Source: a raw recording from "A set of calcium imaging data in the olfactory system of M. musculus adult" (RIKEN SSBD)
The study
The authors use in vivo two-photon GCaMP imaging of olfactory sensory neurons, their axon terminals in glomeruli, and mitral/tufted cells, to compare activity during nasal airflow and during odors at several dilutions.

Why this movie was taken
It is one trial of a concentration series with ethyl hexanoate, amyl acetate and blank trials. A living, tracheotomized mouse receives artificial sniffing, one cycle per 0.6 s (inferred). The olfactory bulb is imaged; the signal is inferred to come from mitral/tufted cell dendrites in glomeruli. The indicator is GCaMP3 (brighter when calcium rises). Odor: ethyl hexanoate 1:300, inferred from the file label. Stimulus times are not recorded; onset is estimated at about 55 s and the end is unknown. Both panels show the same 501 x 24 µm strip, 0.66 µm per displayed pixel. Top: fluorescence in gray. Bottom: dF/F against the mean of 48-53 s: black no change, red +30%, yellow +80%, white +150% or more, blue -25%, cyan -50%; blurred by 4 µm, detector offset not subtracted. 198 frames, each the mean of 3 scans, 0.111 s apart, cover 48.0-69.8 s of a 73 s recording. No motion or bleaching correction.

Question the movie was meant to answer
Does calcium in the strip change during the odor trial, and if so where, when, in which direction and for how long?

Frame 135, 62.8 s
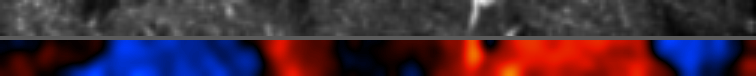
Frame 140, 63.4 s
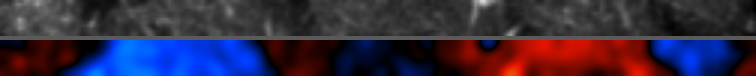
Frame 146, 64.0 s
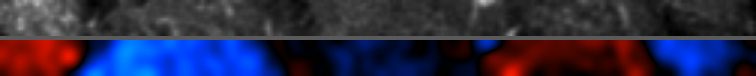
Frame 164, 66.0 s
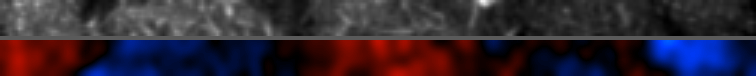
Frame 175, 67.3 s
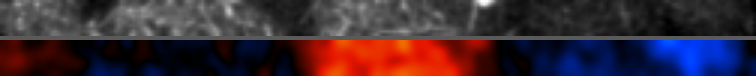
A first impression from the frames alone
Adjacent glomeruli exchange signs around odor end: one rebounds while the other is suppressed. Seen: the neighbour is 5-19% low through odor, crosses its mean at about 61.2 s and reaches 27-29% at sniff peaks near 63.6 s. The brightest glomerulus falls below its mean by 62-63 s, reaching 22-30% low, then recovers by breaths as the neighbour's enhancement fades. Opposite signs meet at a sharp oblique border. Inference: rebound in the neighbour may inhibit the brightest glomerulus through short-axon or periglomerular cells; opposite changes in sensory input to the two are equally possible.

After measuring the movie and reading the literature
Neighbouring smell units swing oppositely when odor ends
When a fruity odor ended, one smell-processing unit in a mouse's brain rose above its resting level while its neighbour dropped below, in two of three trials; in the third, with the weakest odor, the first unit rose while the second merely recovered, so the first unit's rise is not enough to cause the drop, though the cause was not tested.

Each glomerulus of the olfactory bulb collects input from one type of sensory neuron. The decisive experiments for a cause (repeats, imaging sensory input, silencing one glomerulus) are not in this dataset, so only the pattern is shown here.

Seen: in this trial with ethyl hexanoate 1:300, the glomerulus at the strip's end (G1) climbs from -29% during odor to +33% at 64.2 s, while the brightest (G2) falls from +14% to -41%. Unsmoothed sniff-cycle means and both halves of the strip agree. The sign flips at the dark gap between the glomeruli, motion is at most one pixel, and no frames repeat. Averaging cannot create opposite changes side by side. The opposite swing occurs in 2 of 3 ethyl hexanoate trials, and in neither the one amyl acetate nor the one blank trial.

The suggested cause, that G1's rebound inhibits G2, is not supported. G1 rebounds in 3 of 3 ethyl hexanoate trials but G2 takes an extra dip in 2 of 3: after 1:8100 G1 reaches +20% while G2 recovers. At 1:900 G2 is already at -35 to -41% while G1 is still just below rest. Evidence the other way: at 1:900 both start to move in the same sniff cycle; at 1:8100 G2 shows one low cycle (-28 to -34%) as G1 jumps; and the dip is slightly deeper on G1's side. That side is also more suppressed during odor at 1:8100, when G1 is itself low, so the gradient does not single out G1. I leave this rival about 13%.

My preferred account, inferred and untested, is separate offset responses with one trigger, the odor leaving. G1 overshoots on release from suppression. G2's late-odor level is -30% at 1:8100, -18% at 1:900 and +13% at 1:300, and it dips to -39% only after the two stronger odors. If the opposing component at higher concentration fades first, suppression is exposed for one to two seconds. The map comparison did not favour this (r 0.67 against 0.72), and the dips slightly exceed the weak-odor suppression. Inhibition from other glomeruli remains possible; the site of suppression is unknown.

The nearest paper opened, PMC11908152, reports glomeruli suppressed at low and excited at high concentration. PMC8059884 finds mitral/tufted suppression usually accompanied by reduced glutamate input; PMC3578271 and PMC4219419 describe offset responses. What is left is the post-odor dip beside an opposite neighbour, in two trials of one mouse. The source paper was not readable; the record has no text, and the file name suggests its Figure 6 or S6 may plot these traces.

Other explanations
1. G1's recovery inhibits G2 through periglomerular or short-axon cells (about 13%). For: opposite swings in 2 of 3 trials; onset in the same cycle at 1:900 (G1 -25 -> -8, G2 -17 -> -31 between 62.8 and 63.4 s); the dip is slightly deeper on G2's G1 side (-47 vs -38% at 1:300, -44 vs -33% at 1:900). Against: G2 has already dipped to -35/-41% with G1 still at -5/-1%, below its resting level (1:900); at 1:8100 G1 reaches +20% as G2 recovers; at amyl acetate G1 is about +100% at 56 s with G2 at +9% (though G2 falls later); the same side-to-side gradient exists during odor when G1 is itself suppressed (-38 vs -20% at 1:8100), so it does not point to G1. Not excluded, because G1's climb starts below baseline. 
2. Inhibition of G2 from other glomeruli, seen or unseen (about 13%). For: G4 is still +84% at 63 s at 1:300. Against: G3 and G4 were higher earlier, when G2 was less suppressed. 
3. Post-excitatory adaptation in G2 (about 7%). For: G5 falls to -35 to -40% after excitation. Against: at 1:900 G2 was not raised, yet dips to -40%. 
4. Motion, focus, bleaching, valve or air-pressure artefact (about 2%). Against: no shift over 1 px, opposite signs side by side, both halves of the strip agree; in the blank G1 and G2 only drift together within about 12% (G5, however, falls about 25% in the blank from 56 to 61 s, so flow can affect some glomeruli). 
These are circuit-level or cellular alternatives; a receptor-level origin could lie under the best explanation.

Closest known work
Nearest: PMC11908152 (opened): mitral/tufted glomeruli in awake mice; about 10% are suppressed at low and excited at high concentration ('DI'). Same kind of concentration switch as proposed for G2. Left as new: the post-odor dip in 2 of 3 trials and the opposite neighbour; the passages read do not describe either, but I did not read the whole paper. 
PMC8059884 (opened): simultaneous glutamate and calcium imaging; the abstract says suppressive mitral/tufted responses were nearly always accompanied by glutamate suppression, though the Results allow interglomerular inhibition in a small fraction of glomeruli. Differs in measuring input, which this dataset lacks. 
PMC3578271 (opened): offset responses in juxtaglomerular neurons; different cell class. 
PMC4219419 (opened): mitral cells occasionally show off-responses, external tufted cells none; cell bodies, not glomerular tufts. 
PMC8127944 (opened): counts 1 s after odor because inhibition can be followed by rebound excitation in tufted cells; no neighbour-pair analysis in passages read. 
PMC7335155 (opened): inhibitory responses in sensory neurons and glomeruli; a peripheral origin is possible.

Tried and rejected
Tests that could not be run: repeat trials at one dilution, sensory-input imaging, receptor block, silencing G1, recorded odor timing, raw un-averaged files. The spatial-map test did not favour my reading (dip vs in-odor suppression r 0.67, vs late positive map r 0.72). 
My first version said G2 drops before G1 rises; cycle means show both start in the same cycle at 1:900, so it now says only that G2 is down before G1 exceeds its resting level. Lagged correlation: G2 0.11 s before G1 at 1:300 (too short to interpret), 1.1 s at 1:900 (r -0.74; affected by smoothing and the different recovery), none at 1:8100. 
Processing: three-scan averages, gamma, light smoothing, strip and time excerpt. Averaging and sliding smoothing cannot create opposite changes in separate regions; unsmoothed cycle means and both halves of the strip repeat them. Light mixing across the border would pull the two signals together, so would weaken the effect. Baseline choice and detector offset set the percentages, not the direction. The choice of this trial is an excerpt: the strongest ethyl hexanoate trial opened shows it best. 
Motion: 0-1 px. A sub-pixel registration failed on a library error and was replaced. Repeated frames: none. An automatic half-time for G2 at 1:8100 was meaningless.

